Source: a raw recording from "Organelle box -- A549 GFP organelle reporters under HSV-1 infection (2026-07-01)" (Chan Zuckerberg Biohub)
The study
Live A549 human lung adenocarcinoma cells, each well carrying one GFP-tagged organelle marker (NPM1, H2BC21, SLC3A2, ACTB, G3BP1 or CLTA), are left uninfected or given mCherry-tagged herpes simplex virus 1 (HSV-1) at MOI 3 and imaged every 3 h on a spinning-disk confocal.

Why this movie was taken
It is one of 16 fields from infected well B5 with the G3BP1 marker; 9 uninfected fields come from well A5. It was not chosen for what it shows, and fields of one well may overlap. Top left: GFP-tagged G3BP1 (a marker for stress granules), a maximum projection that may not span the cells' whole depth. Top right: label-free phase, one plane. Bottom left: the virus's mCherry, which fills infected cells, one plane. Bottom right: Hoechst (DNA), one plane. Seven frames, at 0, 3, 6, 9, 12, 15 and 18 h after virus was added; 0.351 µm per pixel. Fluorescence is reduced in size, with gamma 0.7 and fixed contrast; the brightest parts can saturate. Bleaching, drift and focus are uncorrected. Cells can move, divide or detach unseen between frames.

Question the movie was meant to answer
Do the G3BP1 signal, cell shape, viral mCherry and DNA stain change over 18 h after HSV-1 is added, and if so, when and in which cells?

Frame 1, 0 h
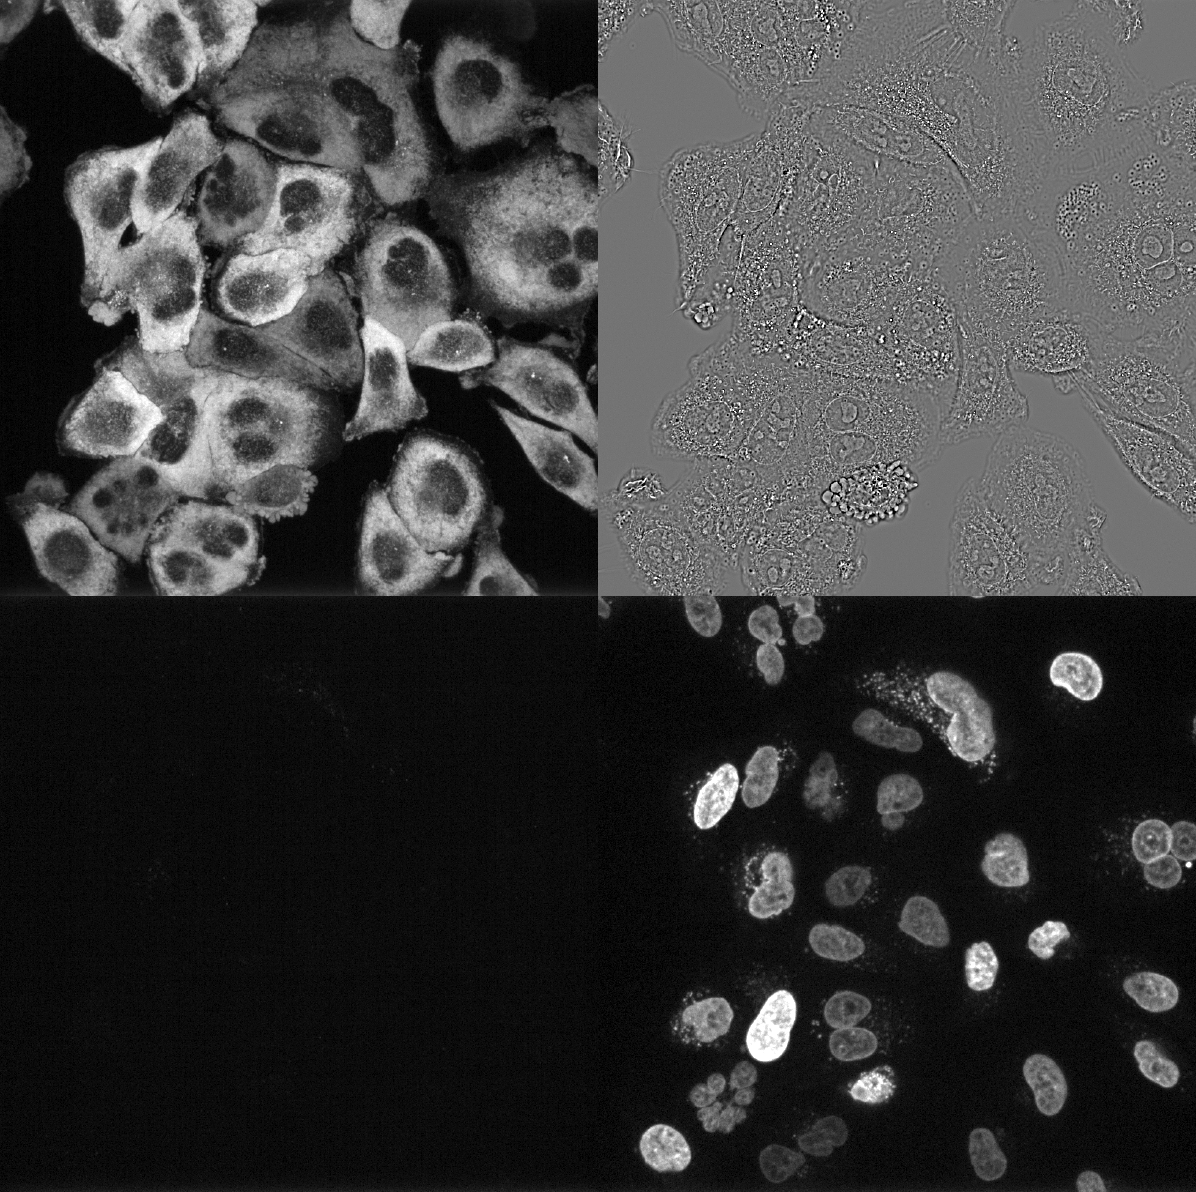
These A549 lung carcinoma cells carry tagged G3BP1, an RNA-binding protein that normally stays dispersed in the cytoplasm. When translation initiation stalls and untranslated mRNA accumulates, G3BP1 condenses with it into stress granules. HSV-1 tests that response: incoming capsids deliver DNA through nuclear pores, and viral genes are expressed and genomes replicated in the nucleus. Double-stranded RNA can activate PKR and halt translation, but in other work wild-type HSV-1 counters this with ICP34.5, Us11 and the RNase vhs, and granules do not accumulate (PMC4810271). At MOI 3, about 95% of cells should receive virus if infection is random.

The cells are still at their pre-expression baseline. G3BP1 fills the cytoplasm and is largely excluded from nuclei, with only a few tiny foci and no widespread granules; its level varies between cells, probably from uneven expression. No cell is filled with viral mCherry; the faint specks beside a large lobed nucleus lie near Hoechst-positive cytoplasmic puncta, so are probably lysosomal autofluorescence or dye, and similar faint specks occur in uninfected wells. Most cells are flat and attached. Several have multiple or lobed nuclei, as uninfected cells do, suggesting earlier division errors. One blebbing cell is packed with bright Hoechst-positive granules around a still smooth-outlined nucleus, so it is stressed but not clearly dying. Because these defects precede viral expression, they cannot later be credited to infection.

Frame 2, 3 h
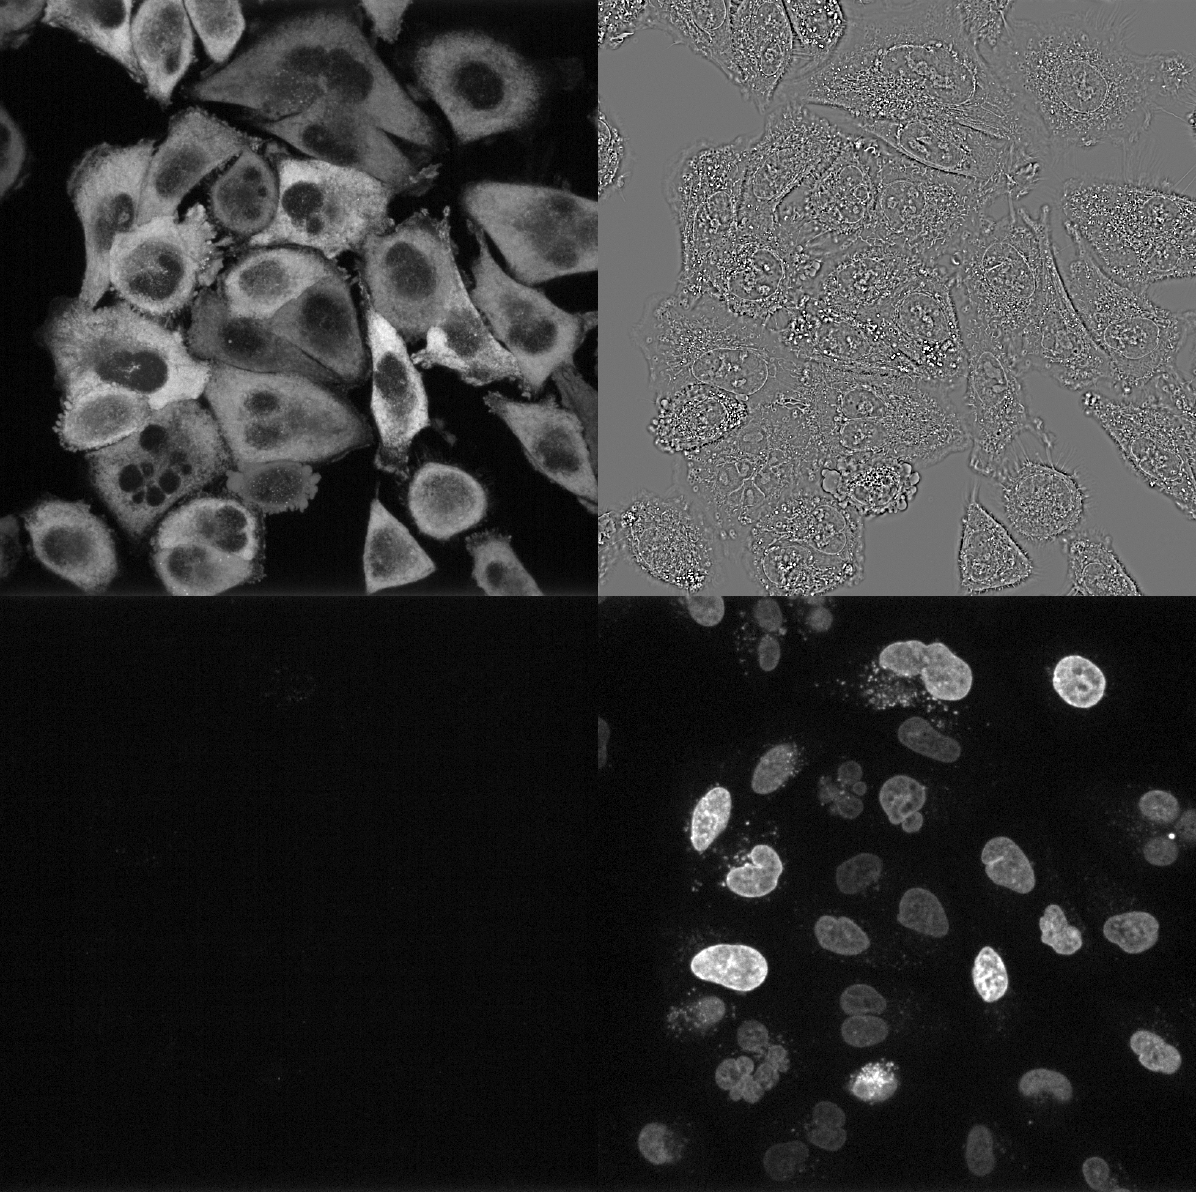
Viral reporter expression is still undetectable, so any infection here is in entry or early gene expression. In other work HSV-1 immediate-early proteins are made by 3 h, and mCherry can lag while it accumulates and matures. The faint specks stay with the Hoechst-positive puncta beside the lobed nucleus, supporting autofluorescence or dye.

G3BP1 remains diffuse, and no stress granules assemble; several small foci seen earlier are gone. This could mean translation continues or that the virus is blocking granule assembly. The mean G3BP1 signal over cells is about a fifth dimmer, whereas uninfected fields change by 6% or less over the same interval, so bleaching explains little of it; protein loss or a change in focus is possible. Fine branched G3BP1 lines across two nuclei are probably cytoplasm in nuclear-envelope folds.

Many cells have shifted or pulled in their margins, and cell cover falls slightly, from 72% to 67%, while uninfected cells are spreading. Two neighbours at the lower edge separated: one rounded, the other became triangular. The rounded cell's uncondensed, crescent-shaped nucleus argues against mitosis. Early cytopathic contraction is therefore plausible, though the change is small and handling may differ between wells. The blebbing cell remains attached, so any death is slow.

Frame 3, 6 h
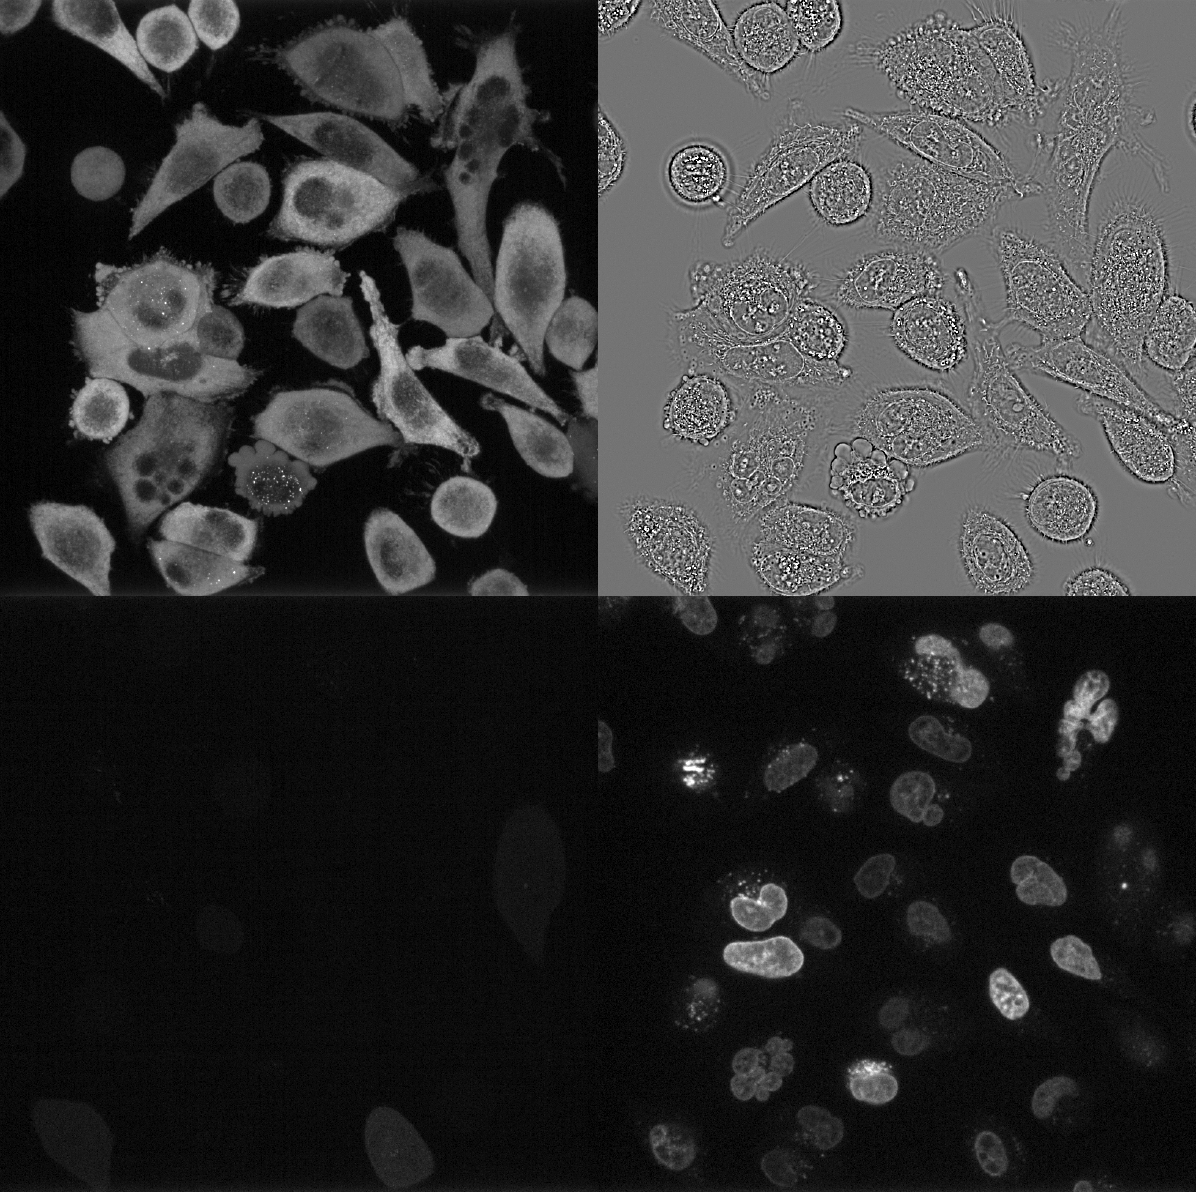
Viral gene expression has now passed the detection limit in a few cells: mCherry faintly fills two cells at the lower edge, a large oval cell at the right and one or two small cells elsewhere. Reporter onset is staggered, probably because entry and early transcription differ between cells; in other work onset varied by more than 3 h even at MOI 5 (PMC5671993).

Most cells have rounded or narrowed and lost neighbour contacts, leaving retraction fibres, and cell cover has dropped from 67% to 53%. Uninfected cells spread over the same hours, so this contraction goes with infection or its inoculum rather than with imaging. It includes many mCherry-negative cells, as expected if cytopathic change precedes detectable reporter.

mCherry-positive cells keep G3BP1 diffuse. Bright foci instead appear in the blebbing cell, a cell with an indented nucleus and one of the lower pair. They may be small stress granules, although Hoechst-positive puncta in the first two leave autofluorescence possible. Weaker nuclear exclusion probably reflects cytoplasm overlying nuclei in thicker cells.

One rounded cell has condensed, bar-like DNA, probably mitotic. At the right, a single bright nucleus appears replaced by a lobed, fragmented one in a narrowed cell, possibly after failed mitosis.

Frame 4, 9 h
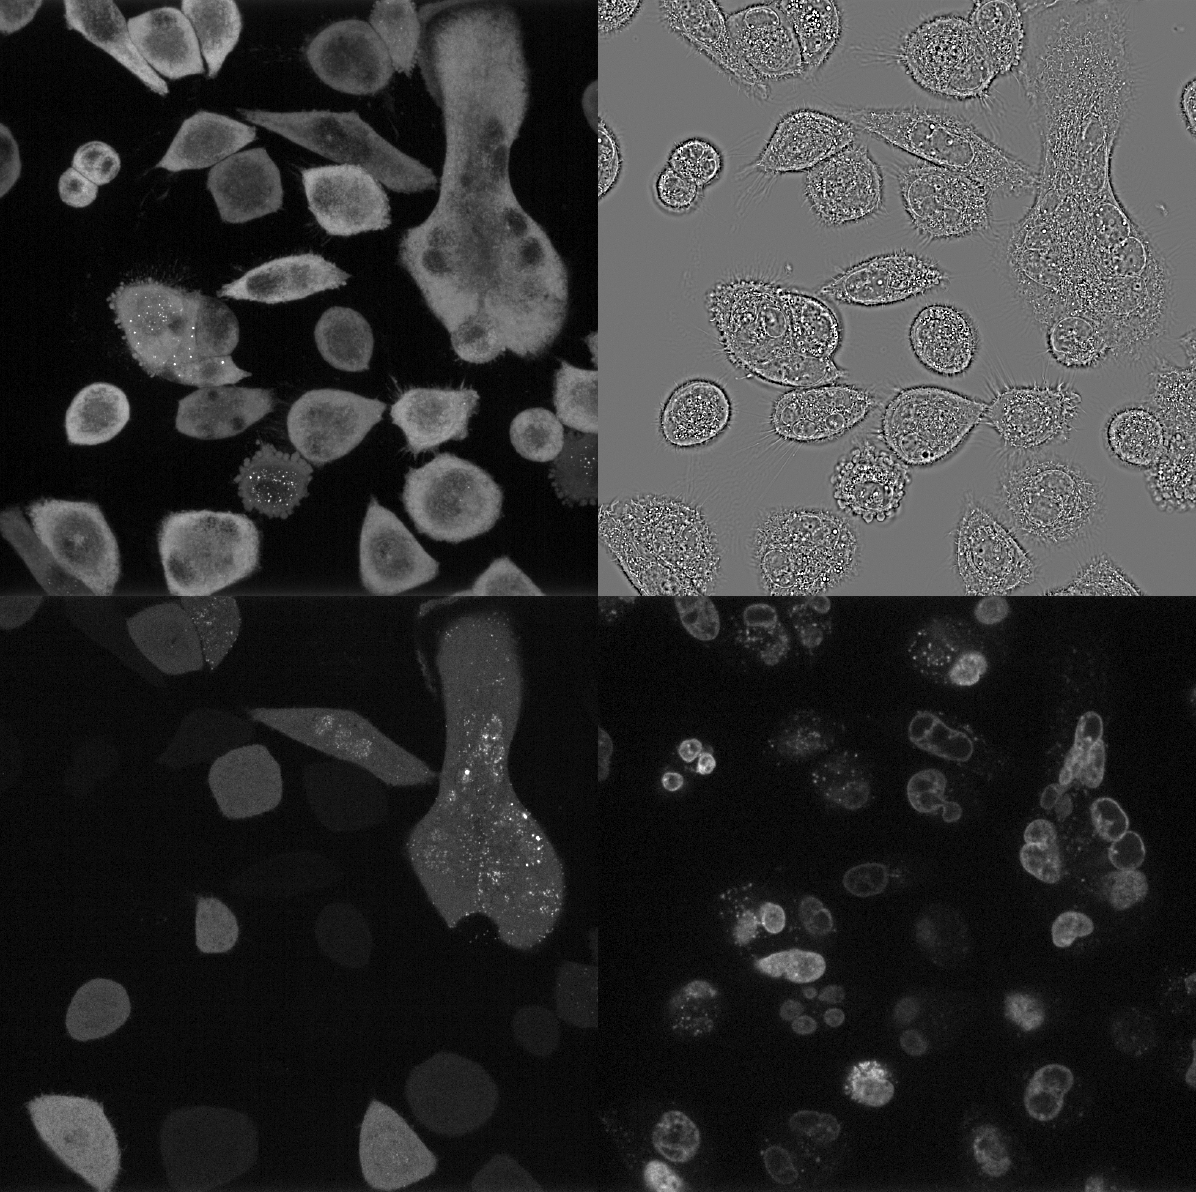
Infection has moved into a strong expression phase, and cells are now fusing. At the right, at least three cells have become one body of about 3,600 µm²: the lobed-nucleus cell, a neighbour with a bilobed nucleus and, apparently, the early mCherry-positive oval cell, which already had three nuclei. These account for most of its nuclei. Only the oval cell had clear reporter at 6 h; mCherry is now nearly even throughout, so the cells share cytoplasm. Viral glycoproteins (gB, gH/gL and gD) probably drive this fusion. An mCherry-negative cell notches its lower edge, apparently unfused. The lower-edge pair also appears merged, with dim mCherry and no foci.

mCherry brightens in both early lower cells and appears in many more, still unevenly. Rim-like Hoechst in the elongated positive cell and the syncytium suggests that replication compartments are displacing chromatin. Bright mCherry puncta there weaken autofluorescence as the whole explanation; aggregates or lysosomal reporter are possible.

G3BP1 remains diffuse in strongly positive cells, consistent with viral suppression of granules; foci persist mainly in mCherry-negative or dim cells, including a second, mCherry-negative blebbing cell at the right edge.

The condensed-DNA cell has become three small bodies, each with DNA, probably after tripolar mitosis, though apoptosis is possible.

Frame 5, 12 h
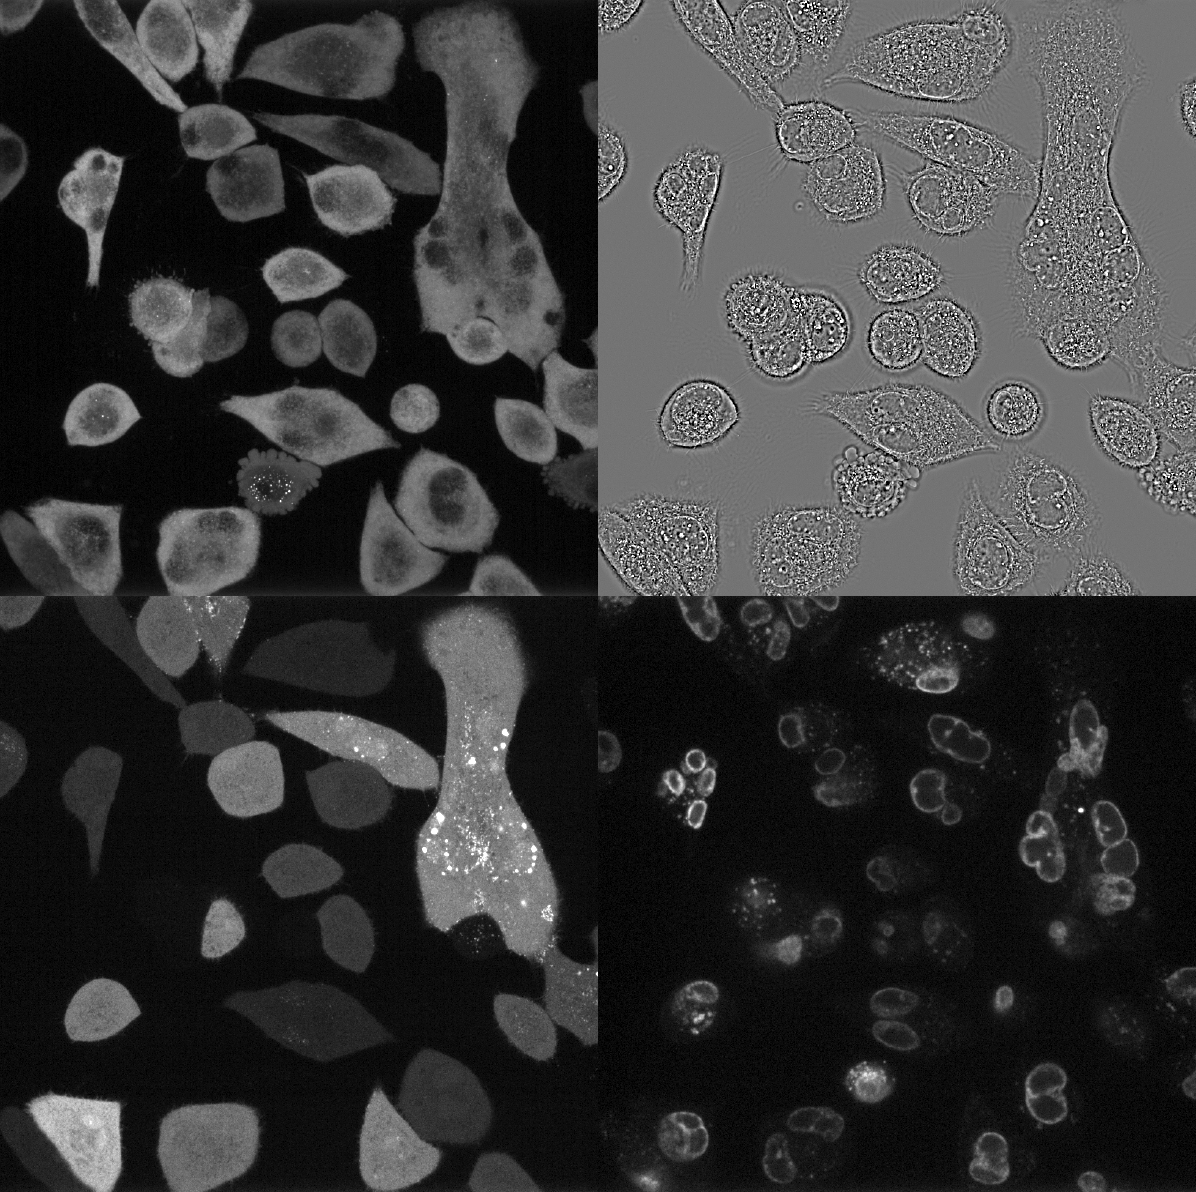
Infection is now spreading into late expression across most of the field. mCherry has risen in nearly every positive cell and appeared in several that had been negative, including the large lobed-nucleus cell near the top, while the blebbing cell and a few small round cells remain negative. Rim-like Hoechst now marks most nuclei, even in dim cells, whereas uninfected nuclei rarely show it, so chromatin is probably being pushed outward by growing replication compartments, as in other HSV-1 work (PMC6832731).

The syncytium keeps its nuclei and brightens throughout. Its mCherry puncta enlarge and brighten around the nuclei, as fewer do in the elongated cell; probably acid-stable reporter is accumulating in lysosomes, or aggregating. The notching neighbour is still unfused.

G3BP1 stays diffuse and is more sharply excluded from several nuclei, probably as those cells flatten; the binucleate cell beside the blebbing one spreads into a spindle as its reporter turns on. Foci have largely faded in the indented-nucleus cell's cluster although Hoechst puncta persist, but remain in the blebbing cell.

The three small bodies have become one tailed cell with about four nuclei, making apoptosis less likely; failed cytokinesis or refusion would explain it. A spiky mCherry-negative cell has shrunk into a sphere with a compact nucleus, possibly dying.

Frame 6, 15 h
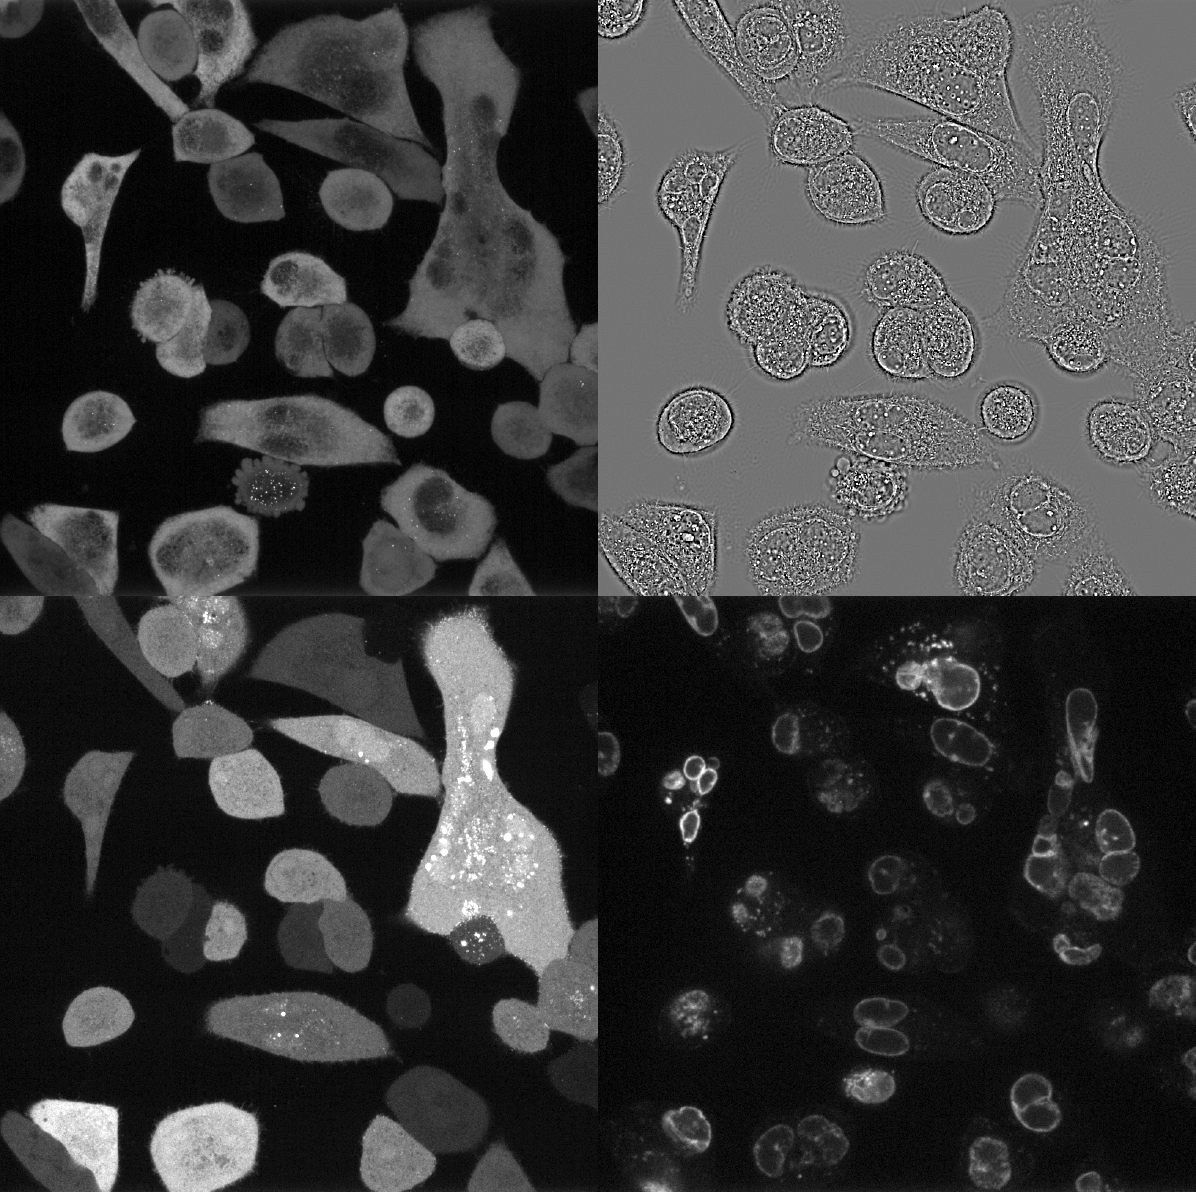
Late viral expression is reaching the slowest cells, so the staggered onset now looks more like delay than resistance. mCherry appears dimly in the shrunken sphere, two members of the small round cluster and one of the neighbouring pair, while the blebbing cell stays negative. Reporter synthesis in the sphere weakens my suggestion that it was dying, although its compact Hoechst signal has blurred, possibly through focus. The second blebbing cell, at the right edge, has smoothed its surface, shows no clear G3BP1 foci and now makes reporter, so blebbing need not mean death. Late entry or secondary infection could explain these delays.

The notching neighbour also brightens and gains mCherry puncta, but its sharp, much dimmer border with the syncytium argues that their cytoplasm remains separate. The binucleate spindle cell rises strongly and develops puncta as well. In the syncytium and elongated cell, mCherry is brighter in some nuclei than in surrounding cytoplasm, perhaps through nuclear retention or because organelles exclude it there.

G3BP1 stays mostly diffuse despite this heavy viral load, so continued suppression remains plausible. Obvious foci persist in the blebbing cell, and small new ones appear around the double nucleus of a dim cell near the lower edge, with a few in its brighter triangular neighbour. Most cells remain attached with rim-like chromatin, showing no widespread lysis.

